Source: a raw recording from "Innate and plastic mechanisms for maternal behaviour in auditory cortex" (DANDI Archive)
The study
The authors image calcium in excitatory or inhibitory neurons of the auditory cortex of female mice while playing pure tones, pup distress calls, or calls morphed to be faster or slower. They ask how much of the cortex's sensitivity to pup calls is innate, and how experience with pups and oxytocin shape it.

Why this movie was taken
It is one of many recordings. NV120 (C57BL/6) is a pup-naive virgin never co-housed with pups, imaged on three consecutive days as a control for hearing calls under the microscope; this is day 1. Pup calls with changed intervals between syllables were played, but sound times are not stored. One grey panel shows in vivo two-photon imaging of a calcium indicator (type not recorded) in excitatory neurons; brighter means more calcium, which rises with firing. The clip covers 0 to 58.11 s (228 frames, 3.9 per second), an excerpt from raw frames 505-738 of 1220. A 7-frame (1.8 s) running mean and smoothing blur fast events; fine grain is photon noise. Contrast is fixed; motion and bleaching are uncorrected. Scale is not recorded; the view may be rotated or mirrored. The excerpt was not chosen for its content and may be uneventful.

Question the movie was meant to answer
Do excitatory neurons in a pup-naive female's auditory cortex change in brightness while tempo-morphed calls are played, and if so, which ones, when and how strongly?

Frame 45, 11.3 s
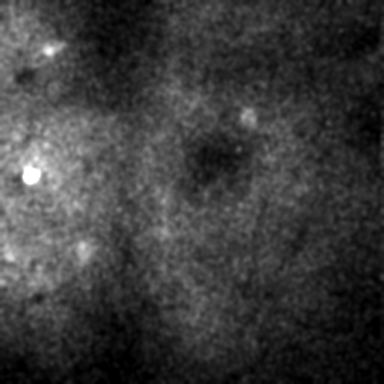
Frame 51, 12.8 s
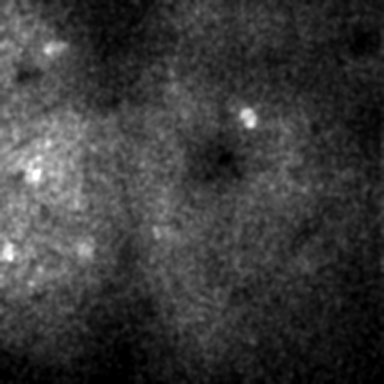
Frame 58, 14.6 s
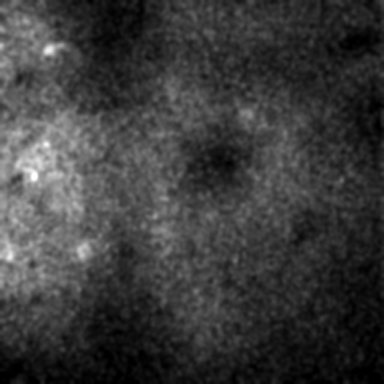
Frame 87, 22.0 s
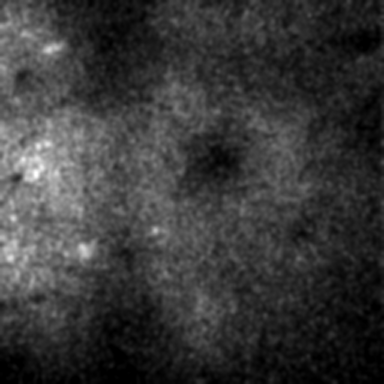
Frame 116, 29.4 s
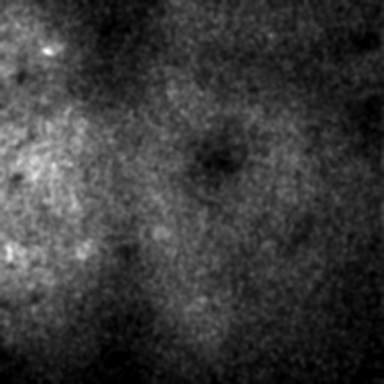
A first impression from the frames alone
Cells may differ in how closely they follow the shared neuropil signal: the gap-edge cell follows it, others fire alone. Seen: the gap-edge cell's two clear responses (near 12.3 and 39.4 s) peak within about half a second of neuropil peaks (11.8 and 39.2 s), and its weak rise near 34 s falls near a roughly 2% neuropil rise. The patch soma's rebound at 9.7 s and the strongest event of the between-patch-and-gap cell (50-53 s) occur without a matching surge. Known: cortical neurons differ in how strongly their firing is coupled to the local population. Inference: the gap-edge cell may be strongly coupled and the others weakly coupled, so averages across naive cells would mix two response classes. Few events; out-of-focus neuropil light or movement could fake the coupling.

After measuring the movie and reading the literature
Cells share field-wide surges; two classes not shown
In a pup-naive mouse's auditory cortex, active cells tend as a group to brighten when the whole field does, and one cell does so somewhat more than two others, but the proposed "follower" joins only 2 of the 5 largest surges and two separate classes of cell are not shown.

First, what could not be tested: without sound times, other days, or a measure of arousal or depth movement, neither the cause of the shared signal nor lasting response classes can be established.

Cortical neurons are known to differ in how tightly they fire with their neighbours. The first reader proposed one follower, beside the dark gap, and two loners. The quoted timings are mostly right: the gap-edge cell peaks at 12.2 and 39.3 s, near neuropil peaks at 11.7 and 39.0 s, while the between cell's late event starts without a surge. The contrast is overstated. The gap-edge cell joins 2 of the 5 largest surges in each of three recordings and is silent at the largest in the focal clip. The between cell's first event starts with the gap-edge cell on the 39 s surge. The patch soma and the between cell are clipped by the display.

Group coupling is solid. In 5 of 5 movies from three naive mice, automatically found cells brighten with distant neuropil more than jointly shifted traces do (mean r 0.10-0.22), also after local subtraction, motion regression and high-pass filtering. In NV120, 5 of 10 named cells reach uncorrected pooled p<0.05.

Whether cells differ stably is mixed. Against it, in NV120 the spread among ten cells is no larger than shuffles in 0 of 3 recordings, pooled p is 0.26 or 0.091 depending on subtraction, and ranks and split halves do not repeat. A simulation had 97% power for classes of weight 0 and 0.3, 73% for 0 and 0.2. For it, the gap-edge cell stays above the other two in both held-out recordings (p=0.0095 or 0.057), and spread exceeds shuffles in both other mice after motion regression and high-pass. Half-to-half ranking repeats in NV108 (rho 0.56, p=0.04) but not significantly in NV103 (0.34, p=0.24). The focal field thus gives no stable ranking, though graded differences remain credible.

A near-5.1 s rhythm in 2 of 5 movies hints at a sound schedule, but the focal clip lacks it and removing it does not weaken coupling.

Averaging and short excerpts limit all timing: 1.8 s running means blur coincidences, display clipping flattens peaks, and 2-5 events per cell can look like classes.

The nearest paper I opened, PMC6458908, already describes continuous, cell-specific coupling on infraslow timescales, partly tied to arousal; PMC7224697 shows it with calcium imaging in visual cortex. The source paper could not be opened. What is left is at most a new setting. The modest form, that cells may differ by degree, is partly supported; 'others fire alone' and two classes are not.

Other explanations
1. Stable graded differences in coupling, about 35%. For: gap-edge exceeds the mean of between and patch in both held-out recordings (0.28, joint p=0.0095, full subtraction; 0.21, p=0.057, 0.7 subtraction). The trio was picked from the focal clip, so this is a fair held-out test. In the two other mice spread exceeds shuffles: NV103 sd 0.311, p<0.005, and after motion regression plus high-pass 0.221, p<0.005 joint, 0.008 independent; NV108 0.258, p=0.010 joint, 0.004 independent. NV108 split-half rho 0.56, p=0.04. In rec_15980737 motion regression gives p=0.049, but 0.127 with high-pass. Against: NV103 split-half rho 0.34, p=0.24; no stable ranking in NV120; with ten cells, some trio differs by this much in 24% of shuffles, though that does not apply to the prespecified held-out trio.
2. Optical or instrumental coupling, about 10% as main cause. For: field change scales with brightness (slope 1.02), as a gain or depth change would; NV103 moves up to 3.5 px. Against: field sd is 1.9% versus events of 50-160%; group coupling survives distant neuropil, proportional local subtraction, motion regression and high-pass in 5/5 (p 0.015 or lower, joint and independent). Depth movement was not measured.
3. Shared sound schedule with different tuning: untested, sound times absent; may underlie either explanation above. Near-5.1 s rhythm in 2 of 5 movies (737, 736), absent in the focal clip and not the dominant period in two other mice; removing it leaves coupling at 0.163 versus 0.170. Noticed post hoc.

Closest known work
Nearest opened: PMC6458908 (Okun 2019, passages): neurons vary continuously in coupling to population rate on fast and infraslow timescales; slow coupling is largely arousal-related and some neurons are anticorrelated. Same: graded, slow, cell-specific coupling. Differs: electrophysiology, not pup-naive auditory cortex with calls.
PMC7224697 (passages opened): broad coupling in two-photon calcium data from mouse visual cortex, 15,281 neurons.
PMC13171287 (passages opened): soloists and choristers are ends of a continuum in macaque V1/V4; some cells change by condition.
PMC5519560 (passages opened): coherent neuropil in mouse V1, over at least 200 um, dependent on brain state.
PMC6737089 (passages opened): variable population activity in mouse auditory cortex, neuropil-subtracted; the passages read show no coupling-rank test.
PMC4449271 (Okun 2015) and PMC10425201 (Dorman 2023, rat sensory cortices): tried, not available. PMC5955878: abstract only.
Left as new: at most the instance in naive auditory cortex during pup calls.

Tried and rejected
Needed but not possible: sound-aligned tuning, day-to-day rank stability, arousal, depth movement. Run: in-plane motion regression, high-pass, joint and independent shifts, split halves, automatic cell lists, power. My first draft used independent shifts and underweighted the two other mice and the held-out trio; corrected here. Per-cell correlation in non-event frames has mixed signs. The 7-frame running mean makes half-second timing coarse and lengthens coincidences (shuffles of the same traces retain this); 1.3 px smoothing and display clipping flatten large events and can lower r for patch and between; 58 s excerpts hold only 2-5 events per cell and could create apparent classes. The pup-experienced movie was not opened, so nothing here is specific to naive mice.

